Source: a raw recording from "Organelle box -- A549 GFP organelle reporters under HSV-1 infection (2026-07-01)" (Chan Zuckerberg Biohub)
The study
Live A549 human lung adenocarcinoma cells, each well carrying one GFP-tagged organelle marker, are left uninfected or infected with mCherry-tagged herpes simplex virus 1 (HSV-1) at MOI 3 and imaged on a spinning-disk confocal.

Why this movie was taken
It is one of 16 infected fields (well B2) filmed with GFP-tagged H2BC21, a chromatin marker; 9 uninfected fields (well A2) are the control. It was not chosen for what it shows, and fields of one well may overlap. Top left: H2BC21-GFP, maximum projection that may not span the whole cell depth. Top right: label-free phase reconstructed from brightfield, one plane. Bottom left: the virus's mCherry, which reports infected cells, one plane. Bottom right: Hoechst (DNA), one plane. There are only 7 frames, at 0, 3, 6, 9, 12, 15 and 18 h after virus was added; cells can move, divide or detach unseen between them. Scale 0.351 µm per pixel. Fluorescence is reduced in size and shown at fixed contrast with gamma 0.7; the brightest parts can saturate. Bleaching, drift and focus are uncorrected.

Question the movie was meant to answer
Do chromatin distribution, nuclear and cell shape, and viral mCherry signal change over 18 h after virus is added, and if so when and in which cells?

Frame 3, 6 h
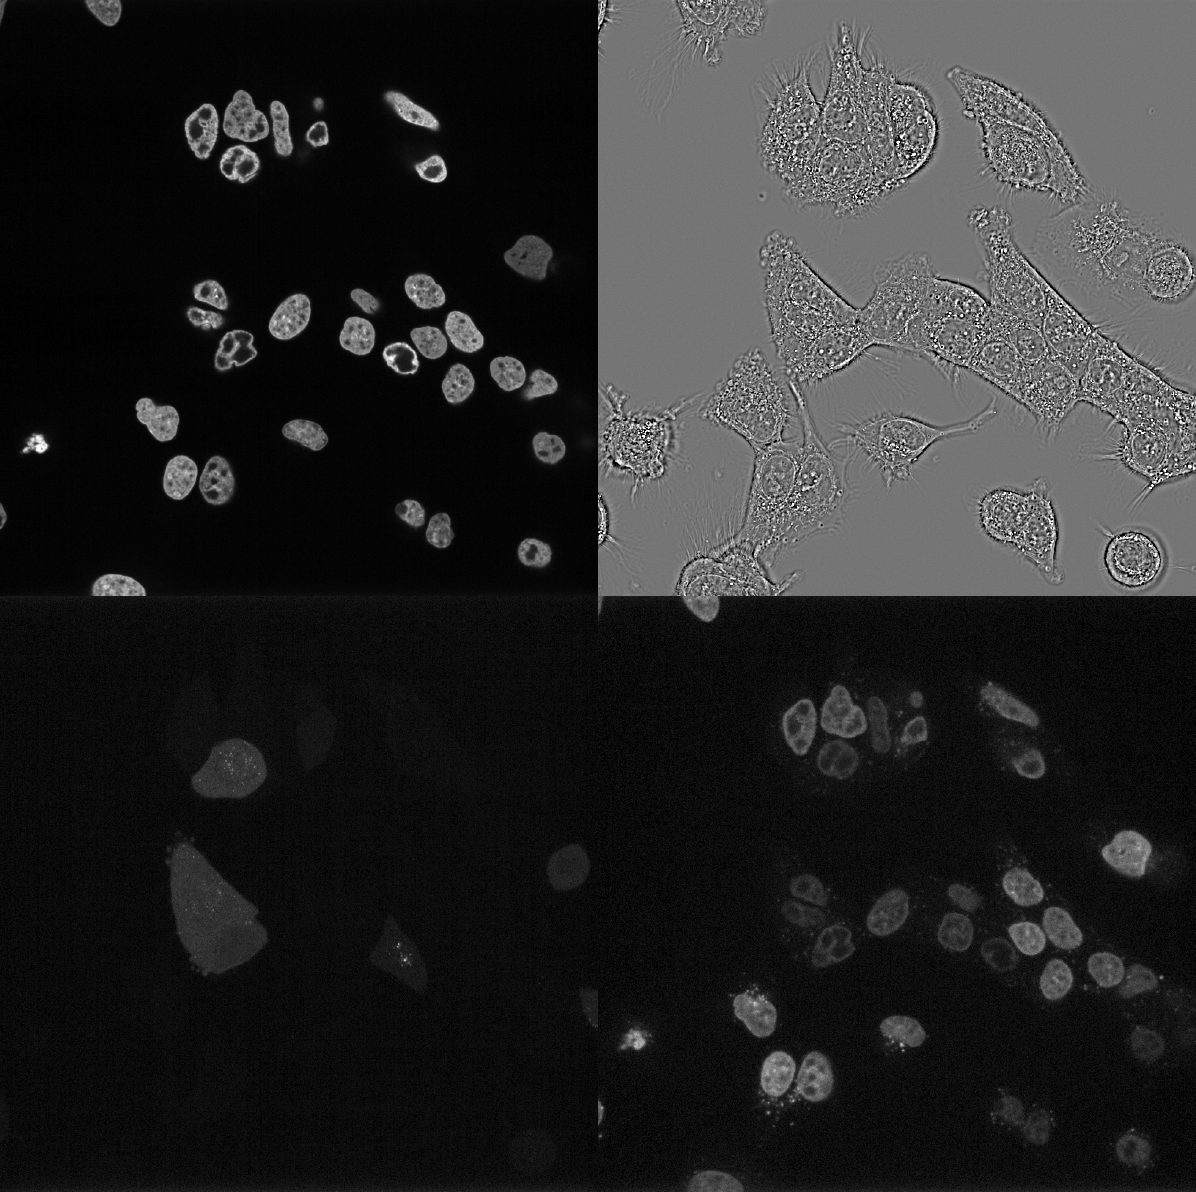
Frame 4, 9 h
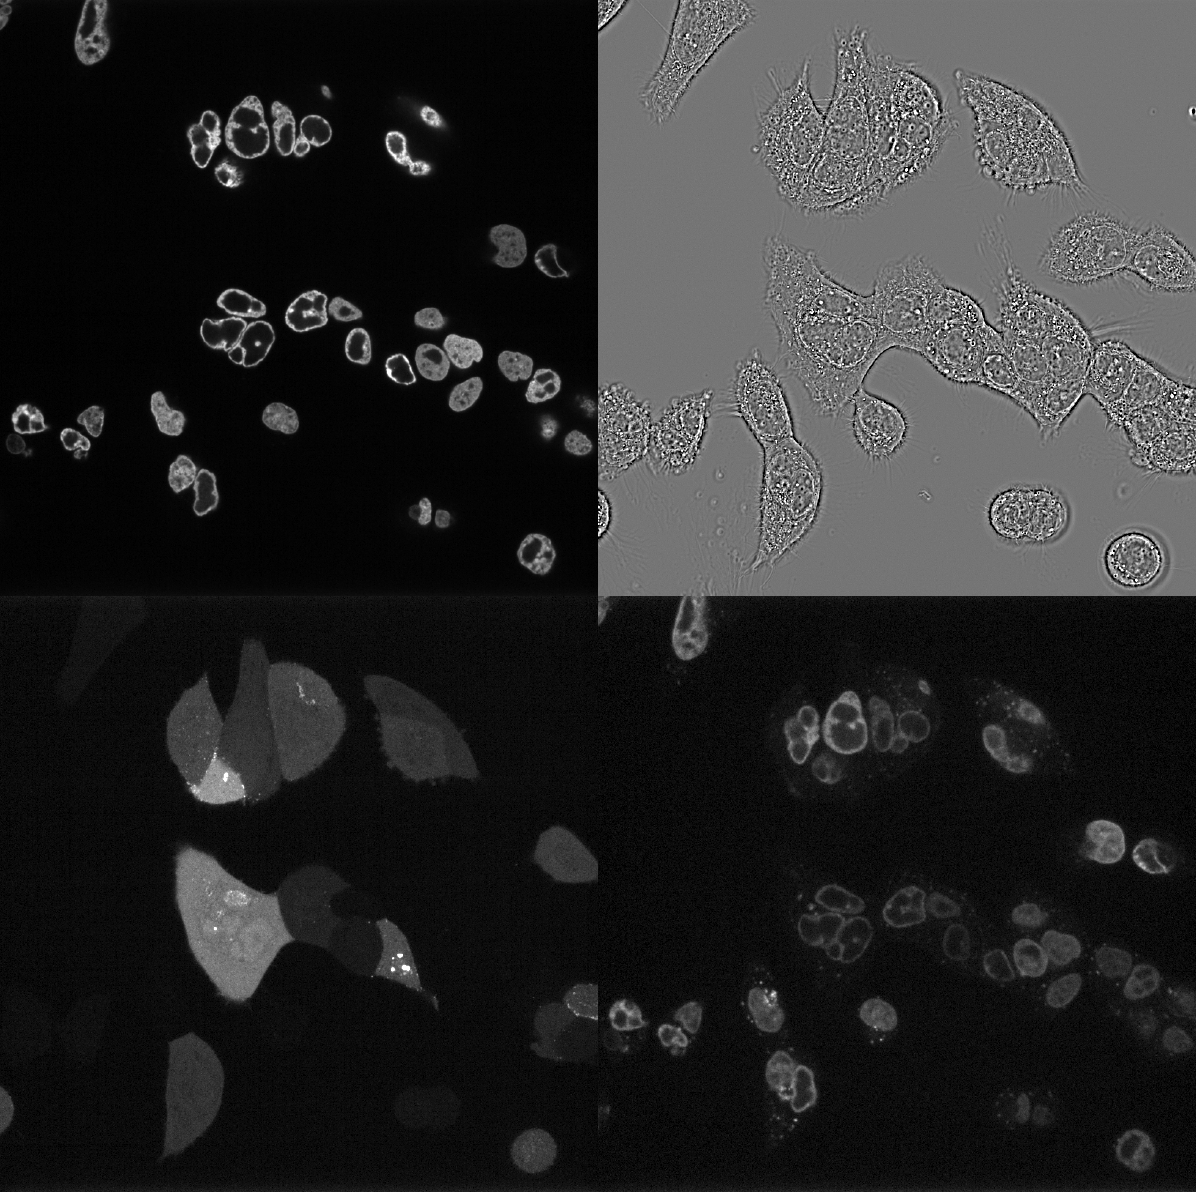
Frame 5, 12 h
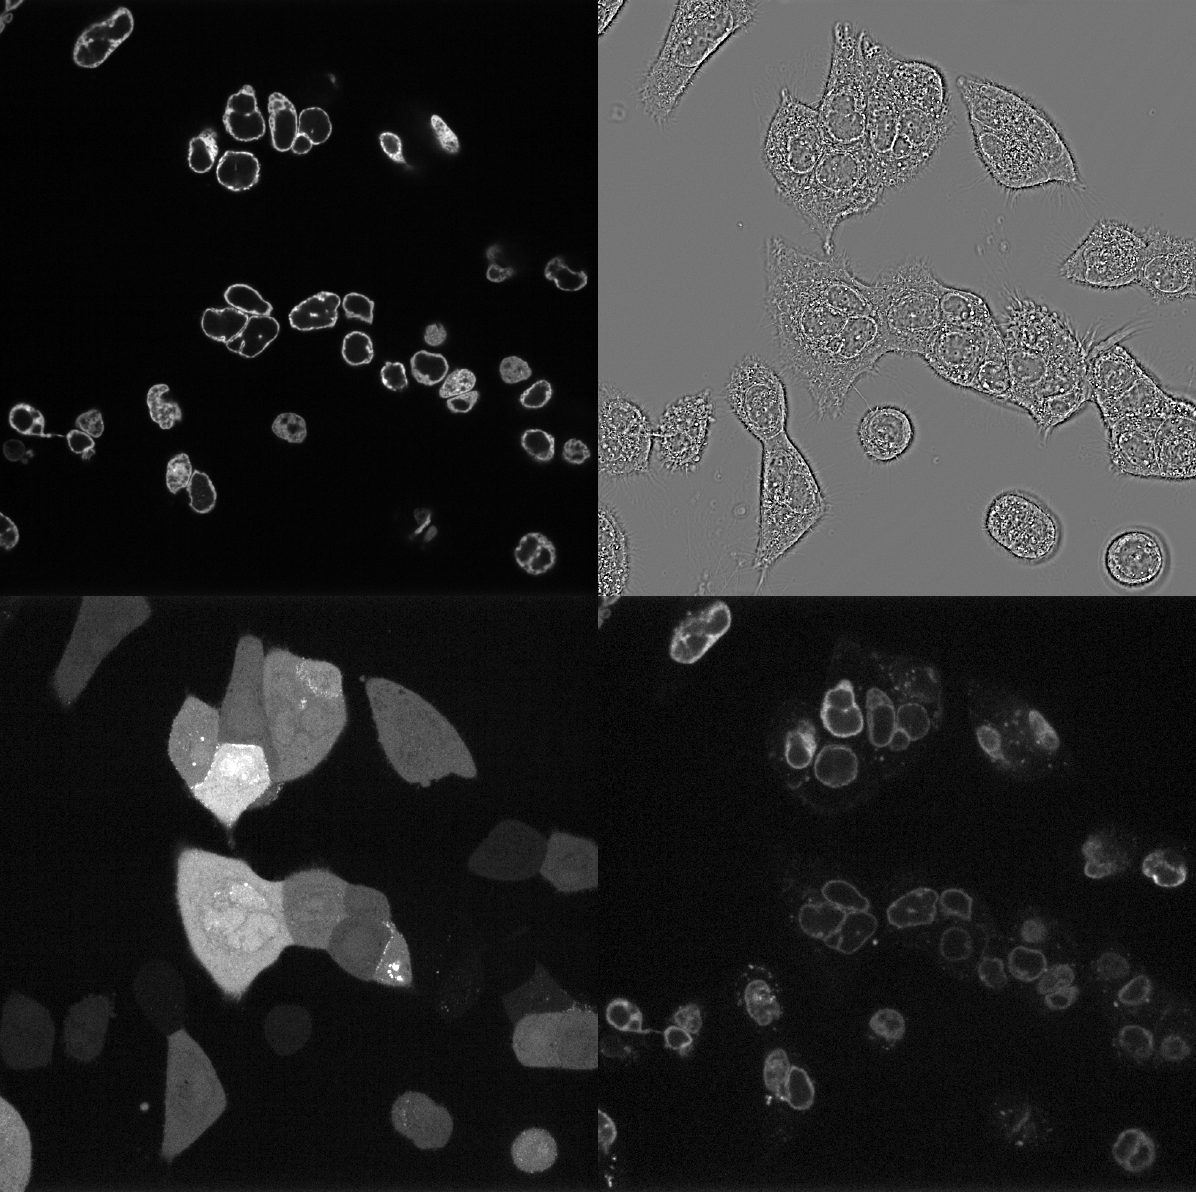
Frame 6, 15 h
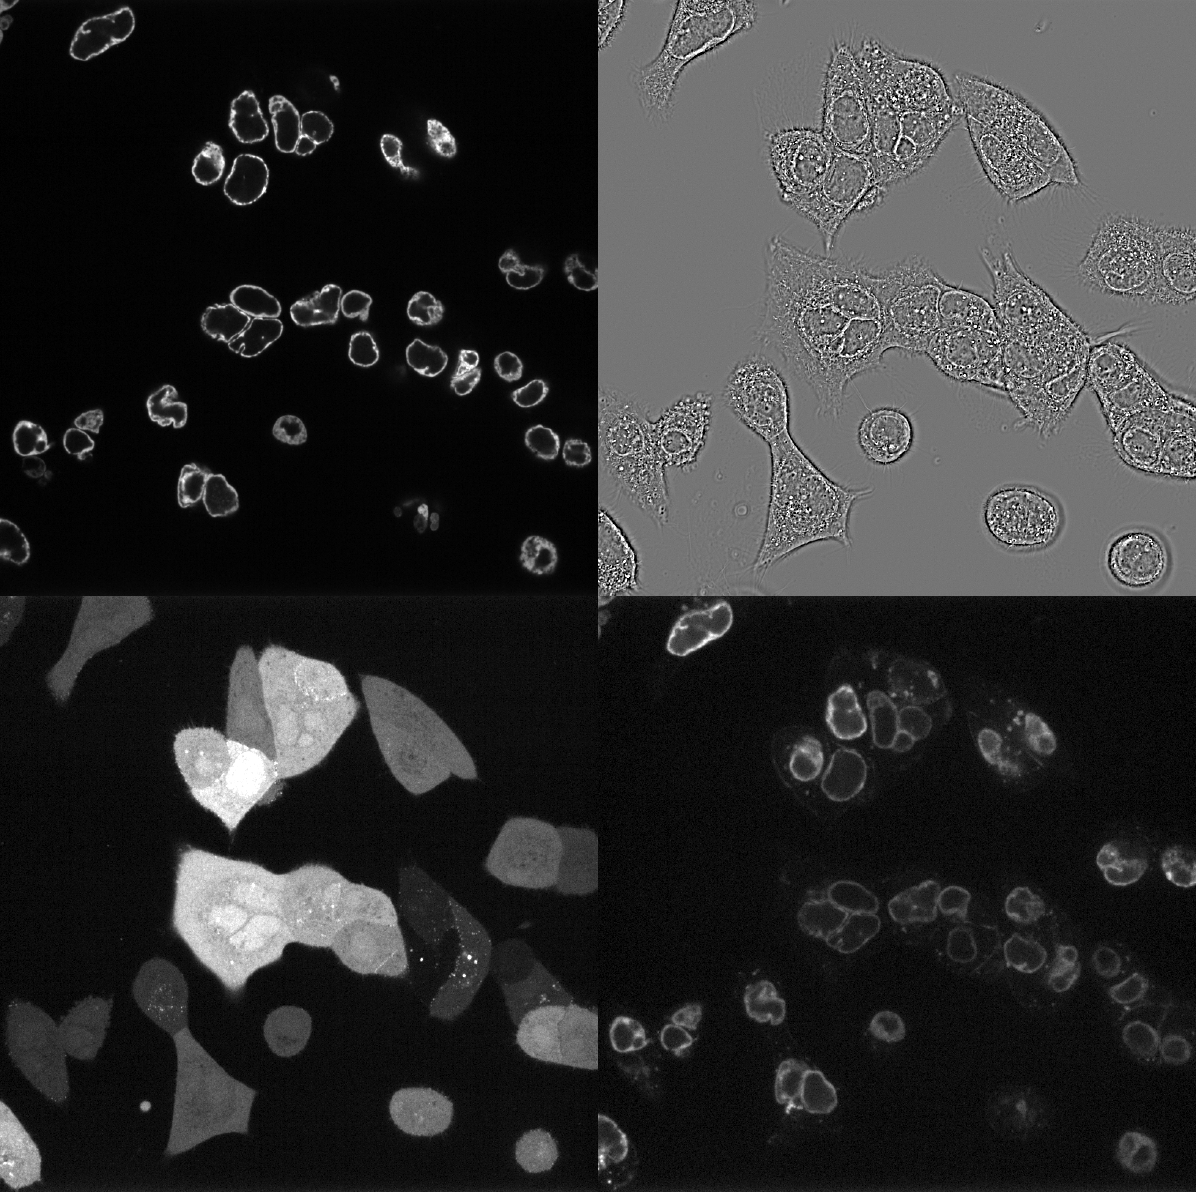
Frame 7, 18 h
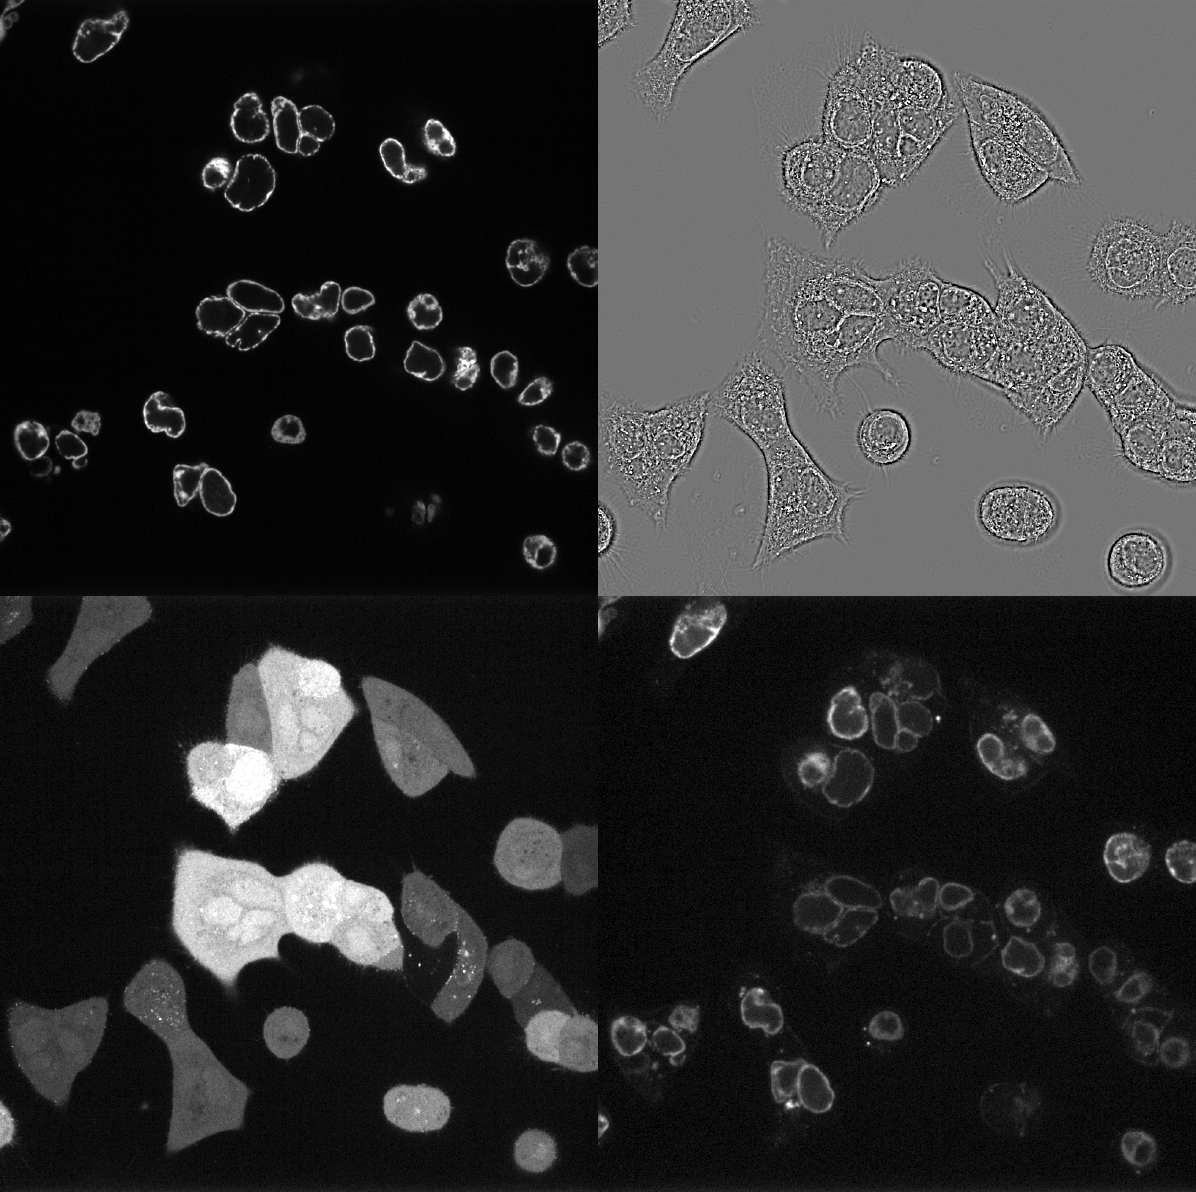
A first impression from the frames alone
Host chromatin is fully displaced in cells that make almost no viral reporter. Frames: the right-island nucleus has an H2BC21 rim around a cleared interior by 12 h. Its mCherry stays weak and does not brighten from 15 to 18 h, at about 3% of the merged middle group's signal above background (earlier measurement). Left-edge nuclei are rimmed at 9 h with mCherry barely above background. Established knowledge: growing HSV-1 replication compartments push host chromatin outward. Inference: replication, or another chromatin-displacing step, may proceed while reporter expression is late, blocked or lost. The plateau argues against simple lag. An mCherry threshold would then undercount infection.

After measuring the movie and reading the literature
One infected cell: fully rimmed, barely red
One infected lung cell pushed its chromatin to the edge of its nucleus as completely as its neighbours while making about a twelfth of the typical amount of the virus's red reporter at 18 h, but it was the only such cell among 75 rimmed nuclei in four filmed fields, and its reporter was low rather than absent.

The deciding test cannot be run here: nothing in these movies labels viral DNA or replication proteins. When HSV-1 replicates, its compartments press host chromatin against the nuclear envelope (PMC6832731). The first reader saw such rims with almost no viral mCherry and suggested that replication and reporter can separate.

One cell fits, of 75 rimmed nuclei at 18 h in four of 16 infected fields. Its nucleus is partly hollow at 9 h and fully rimmed from 12 to 18 h, core/rim H2BC21 0.11-0.15, as cleared as typical rimmed nuclei (0.16-0.18). Hoechst agrees. Its mCherry is 7.9, 18.2 and 25.8 at 12, 15 and 18 h, against rimmed medians of 199, 270 and 310, the lowest each time.

Three parts of the claim weaken. The reporter is low, not absent: a step of about 10 marks the cell's lower edge. The plateau is unsettled: the cytoplasm step is flat at 8-10, but the nuclear value rises, perhaps partly from neighbour halo. The weaker examples are lag: left-edge cells go from 17 at 9 h to 172-183 at 18 h (raw).

No other infected movie (0 of 3) has such a lasting case. One cell in field_B_2_7 was rimmed and near background at 9 h, then rose slowly to 46. With a threshold from uninfected nuclei, no rimmed nucleus is missed at 12-18 h. None of 658 uninfected measurements is rimmed. Against an ordinary reading, the cell is 4.6 robust SD below the median at 12 h, and 85 tracked rim onsets had median mCherry 109 against 7.9 here. Bright unrimmed nuclei are commoner (11-20 per time), and rim and brightness correlate only weakly.

The display could not easily create this. Maximum projection would tend to fill a hollow nucleus, not make one, and single-plane Hoechst is hollow too. mCherry is one plane, so out-of-plane signal is possible but unlikely: the Hoechst slice catches this nucleus, though the record does not say the planes match. Gamma was undone; clipping cannot produce a 12-fold deficit.

The best reading (about 65%, inferred) is a late, low-expressing infection, perhaps from few genomes. PMC5161387, the nearest paper opened, shows dim mCherry HSV-1 cells that still replicate, fewer genomes. A specifically impaired reporter is possible (about 12-15%). What is left as new is one living cell with a complete rim and very low reporter. No paper accompanies the record.

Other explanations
1. Reporter specifically uncoupled from replication (defective or damaged genome, promoter silencing, late block): about 15%. For: complete rim, flat cytoplasmic step, lowest at three times. Against: some reporter present; 1 of 75 rimmed nuclei; no viral marker. Test needed (viral DNA or ICP8 stain) cannot be run.
2. Loss of mCherry by leakage or death: about 7%. Against: no earlier bright phase at 3 h sampling, outline kept in phase, nucleus grows 1101 to 1337 px. A pulse between frames is not excluded.
3. Rim without replication: about 6%. Against: 0 of 658 uninfected measurements, and the same partial-cavity-to-rim course as reporter-positive neighbours. Not excluded for one cell.
4. Single-plane sampling misses its mCherry: about 4%. Against: the Hoechst slice shows this nucleus with a clear core and mCherry fills other nuclei. The record does not say that the two slices share a z.
5. Wrong pairing of nucleus and dark area: about 3%. Against: contours lie inside the dark area at 12-18 h. Halo would inflate, not lower, the reading.

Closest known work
PMC5161387 (opened, passages): closest. HSV-1 with mCherry from a CMV promoter, single cells followed 18 h; fluorescence varies widely, relative level is largely kept, correlates with replicating genome number (r 0.57 and 0.50 at MOI 10 and 100). Same: dim yet replicating cells. Differs: Vero and other cells, higher MOI, host chromatin not scored in the passages read; our reporter's promoter is unknown. Left as new: one living cell in which a complete chromatin rim and a very low reporter are seen together.
PMC6832731 (opened, passages): H2B-ECFP displaced from EYFP-ICP4 compartments to the periphery, live imaging at MOI 5, concurrent with compartment enlargement. Same: the rim. Differs: reporter-positive cells.
PMC12153267 (opened, passages): MOI 5, HeLa, 24 h; 25% of cells positive for the immediate-early reporter and negative for the late one. Differs: flow cytometry, no chromatin.
PMC6570482 (opened, passages): ICP4 varies about 100-fold among positive cells. Differs: no chromatin rim.
PMC7948757 (opened, passages): early/late dual reporter stages infection; chromatin displacement cited as known.
PMC10374626, PMC10901367 (opened, passages): heterogeneity; no rimmed-but-dim claim in the passages read.
PMC5138200, PMC5671993 (abstracts only): limited genomes per cell; onset varies by more than 3 h.

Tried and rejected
Persistent rimmed-dim cells sought under three rim definitions in four infected fields: one. Extra cells fall below 10% of the rimmed median at single times (strict definition, 3 at 15 h; loose, 3 at 9 h).
Undercounting by an mCherry threshold: with a cut-off from uninfected nuclei (3.1), none of 39, 73, 83 or 75 rimmed nuclei is missed; with the uninfected maximum (4.2), 1 of 39 is missed at 9 h and none later. Not supported beyond that, except for a high threshold.
Lowest non-rimmed nuclei at 15-18 h (field_B_2_2 near 3, field_B_2_7 near 17) are uncleared, not examples.
Core/rim ratio and mCherry correlate only weakly across nuclei (Spearman -0.37 at 12 h, -0.23 at 18 h), so rim and brightness are loosely coupled in general; this counts in favour of the reader's broader idea.
Field overlap by cross-correlation: no consistent shift between 0 h and 12 h. Tracking is mutual nearest neighbour at 3 h spacing and can mismatch. Segmentation of unrimmed-bright nuclei was not checked one by one. 12 of 16 infected fields were not examined.

